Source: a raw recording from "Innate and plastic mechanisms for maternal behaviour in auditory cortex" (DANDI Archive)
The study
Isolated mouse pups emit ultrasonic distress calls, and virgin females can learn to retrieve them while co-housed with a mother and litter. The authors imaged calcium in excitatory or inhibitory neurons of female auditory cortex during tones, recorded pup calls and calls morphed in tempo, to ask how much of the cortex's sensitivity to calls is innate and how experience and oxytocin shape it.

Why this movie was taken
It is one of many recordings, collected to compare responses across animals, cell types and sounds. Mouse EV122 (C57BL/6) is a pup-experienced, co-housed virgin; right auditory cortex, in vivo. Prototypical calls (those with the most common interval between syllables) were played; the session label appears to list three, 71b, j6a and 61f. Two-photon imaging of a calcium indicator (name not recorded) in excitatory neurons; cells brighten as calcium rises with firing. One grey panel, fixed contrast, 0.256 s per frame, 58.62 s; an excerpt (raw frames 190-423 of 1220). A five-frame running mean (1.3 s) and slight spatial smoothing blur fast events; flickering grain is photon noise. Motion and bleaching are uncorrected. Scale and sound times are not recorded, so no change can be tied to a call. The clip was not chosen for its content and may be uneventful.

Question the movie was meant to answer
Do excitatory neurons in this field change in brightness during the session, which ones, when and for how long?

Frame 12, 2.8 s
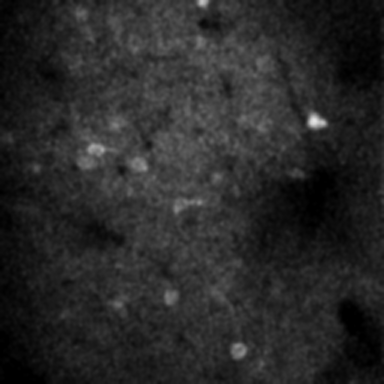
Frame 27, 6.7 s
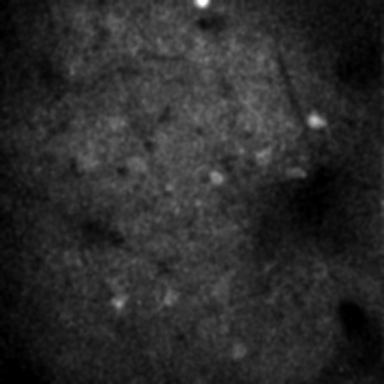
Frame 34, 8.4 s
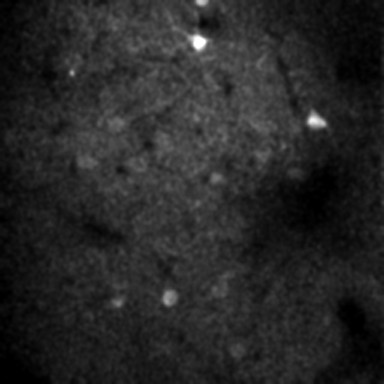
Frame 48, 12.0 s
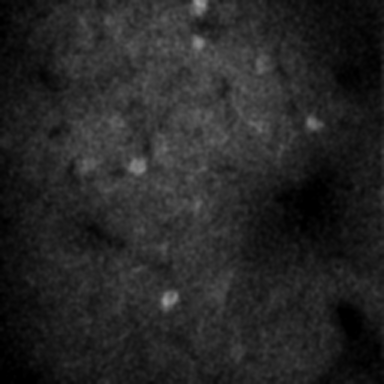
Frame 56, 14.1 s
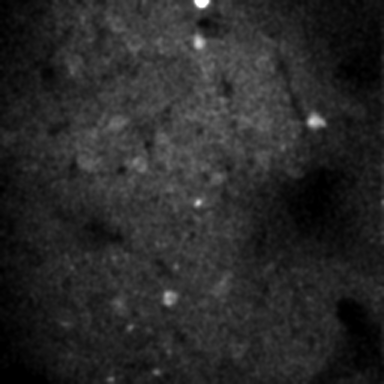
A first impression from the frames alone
The ensemble fits a clock of about 10.2 s, with one nearly silent beat near 13.6 s. Seen: the group is bright near 3.3, 24.1, 34.8, 44.3 and 54.5 s. Inference: the first gap (about 21 s) is close to two of the later intervals, so all five events fit a spacing of about 40 frames with a missing beat near 13.6 s. At that beat the tissue has just slid; the mid-field spot brightens and the far-below soma is at most a faint ring. By arithmetic, 1220 raw frames is 30 periods of 40 frames plus 20, which would suit about 30 evenly spaced sounds, for example three calls repeated. That is a guess, since no sound times are known. If the clock is the sound, these cells are the best candidates for call responses, and the unequal sizes (weak at 24.1 s, strongest at 44.3 s) could reflect which call was played, adaptation or brain state. If it is not the sound, the cortex has a slow internal rhythm. Limits: five events, 1.3 s averaging and some depth change.

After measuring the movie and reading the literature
Listening cortex flashes on a hidden 10-second beat
Three cell bodies and a neurite in one mouse's hearing cortex brighten together on five of six beats spaced 10.2 seconds apart, and brightness in five other recordings, pooled, rises at the same point of the recording clock, so the beat is probably the unrecorded schedule of the experiment and most likely of the played pup calls.

What cannot be tested comes first: no sound times, silent session or behaviour film exists here, so sound as the cause is inferred. A blind search for a period in the five other movies puts 40 frames first but is not significant after correction (p=0.14-0.19).

The observation holds. Three cell bodies and a bent neurite brighten together on 5 of 6 beats, with half-rises at frames 11, 92, 133, 172 and 211: a 40.05-frame lattice with errors up to 1.3 frames, which random onsets match in 0.35% of draws even with a free period. The neurite is weak at one beat, and the group also has small off-beat rises.

Five events cannot separate an experiment's clock from a slow rhythm. A clock should keep its phase from the start of each recording, even in other mice. I took the phase (3 of 40 raw frames) from the main movie before viewing the others. Brightness there rises on average in 5 of 5 movies, but only 1 of 5 is significant alone; 20 of 28 single beats rise. Pooled, p is 0.0001-0.0003; in the three other mice alone, 0.002; with any movie left out, at most 0.0016. Regressing out displacement weakens it (pooled p=0.003; same mouse 0.11). Neighbouring periods 39 and 41 show nothing, though period 30 gives 0.006. Cell onsets agree pooled (80 vs 49) but not in movie 625. Recording lengths of 1220 and 2020 frames equal 30 and 50 such trials plus 20.

The missing beat near 13.6 s is not silent for the tissue: field brightness and three other cells rise, but a tissue slide just before makes this one case weak. In a second session of the same field the group fires on 3 of 5 beats, and once clearly off-beat. So I read it as a co-active group recruited to a varying degree, probably by calls, and sometimes without them. Unequal sizes do not follow a repeating three-call order, and a lasting displacement after about 40 s bars reading them as adaptation.

Frame averaging can sharpen apparent synchrony and shift onsets by two frames, but cannot make a 40-frame period. Movement evoked by sound (PMC9905016) remains open.

Biologically this is ordinary: time-locked pup-call activity in experienced females is established (PMC13321355) and is what the study measured (record). The source paper could not be opened; its Methods may state the interval. What remains is practical: trial timing for these files may be recoverable from the pixels.

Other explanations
1) Slow internal rhythm or chance alignment (about 10%): should not share the phase from recording start between mice; against it, other mice p=0.002 (0.007 motion-regressed). For it: no significance in most single movies, failed blind scan, off-beat group events (raw 1385 in 495). 2) Sound-evoked movement or arousal driving the cells (about 12%): PMC9905016 shows this in visual cortex; untestable here. 3) Motion or focus artefact (about 3% for timing): displacement peaks in main are off-beat and the four structures brighten locally, but regressing displacement weakens the pooled effect from 0.70 to 0.58 SD (p=0.003), so some of it may be motion. 4) Seam or light artefact every 40 frames (about 2%): brightness climbs over 4-6 frames from phase 0-2 and then falls, different cells rise at different beats; not fully excluded because frames were averaged. Depth change likely contributes to unequal amplitudes.

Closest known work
Nearest opened: PMC13321355 (passages), which states that mothers and experienced virgins, not naive virgins, show pup-call-evoked time-locked activity in left A1, citing earlier work. Same: call-locked cortical activity in experienced females; differs: a background statement, left side, no co-active group. PMC7459331 (passages): sparse layer 2/3 cells bursting to trained sounds with high trial-by-trial reliability; differs: this group skips or weakens on some beats. PMC8387235 (passages): co-housed virgins gain call responses in left auditory cortex by single units and photometry; not cellular imaging. PMC9905016 (passages): the movement rival. PMC11538960 (little relevant returned). PMC12866753, PMC5830453, PMC7728401: search openings only, not opened. Left as new: only the recovered 40-frame timing for these files, which is bookkeeping that the unread Methods may state.

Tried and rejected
Three-call repeating order with fixed responses: sizes three beats apart do not match for the ring soma (108 and 55; -5 and 158; 32 and 124); a shuffled order stays open. Rayleigh test at period 40 within single other movies: not significant with bursts kept whole (p=0.23-0.68). Per-cell reliability at phase 3: clear excess only in main. Blind period scan: 40 first, not significant. Registration of 488 to main failed (r=0.08), a different field. Processing as cause: the centred 5-frame mean (3 in 555 and 625) and smoothing can move onsets by about 2 frames earlier and inflate apparent synchrony within about 1.3 s, but cannot create a 40-frame spacing or a phase shared between files; the excerpt limits the count to six beats and its position was not chosen by content. My absolute phases assume the stated raw frame ranges are right.

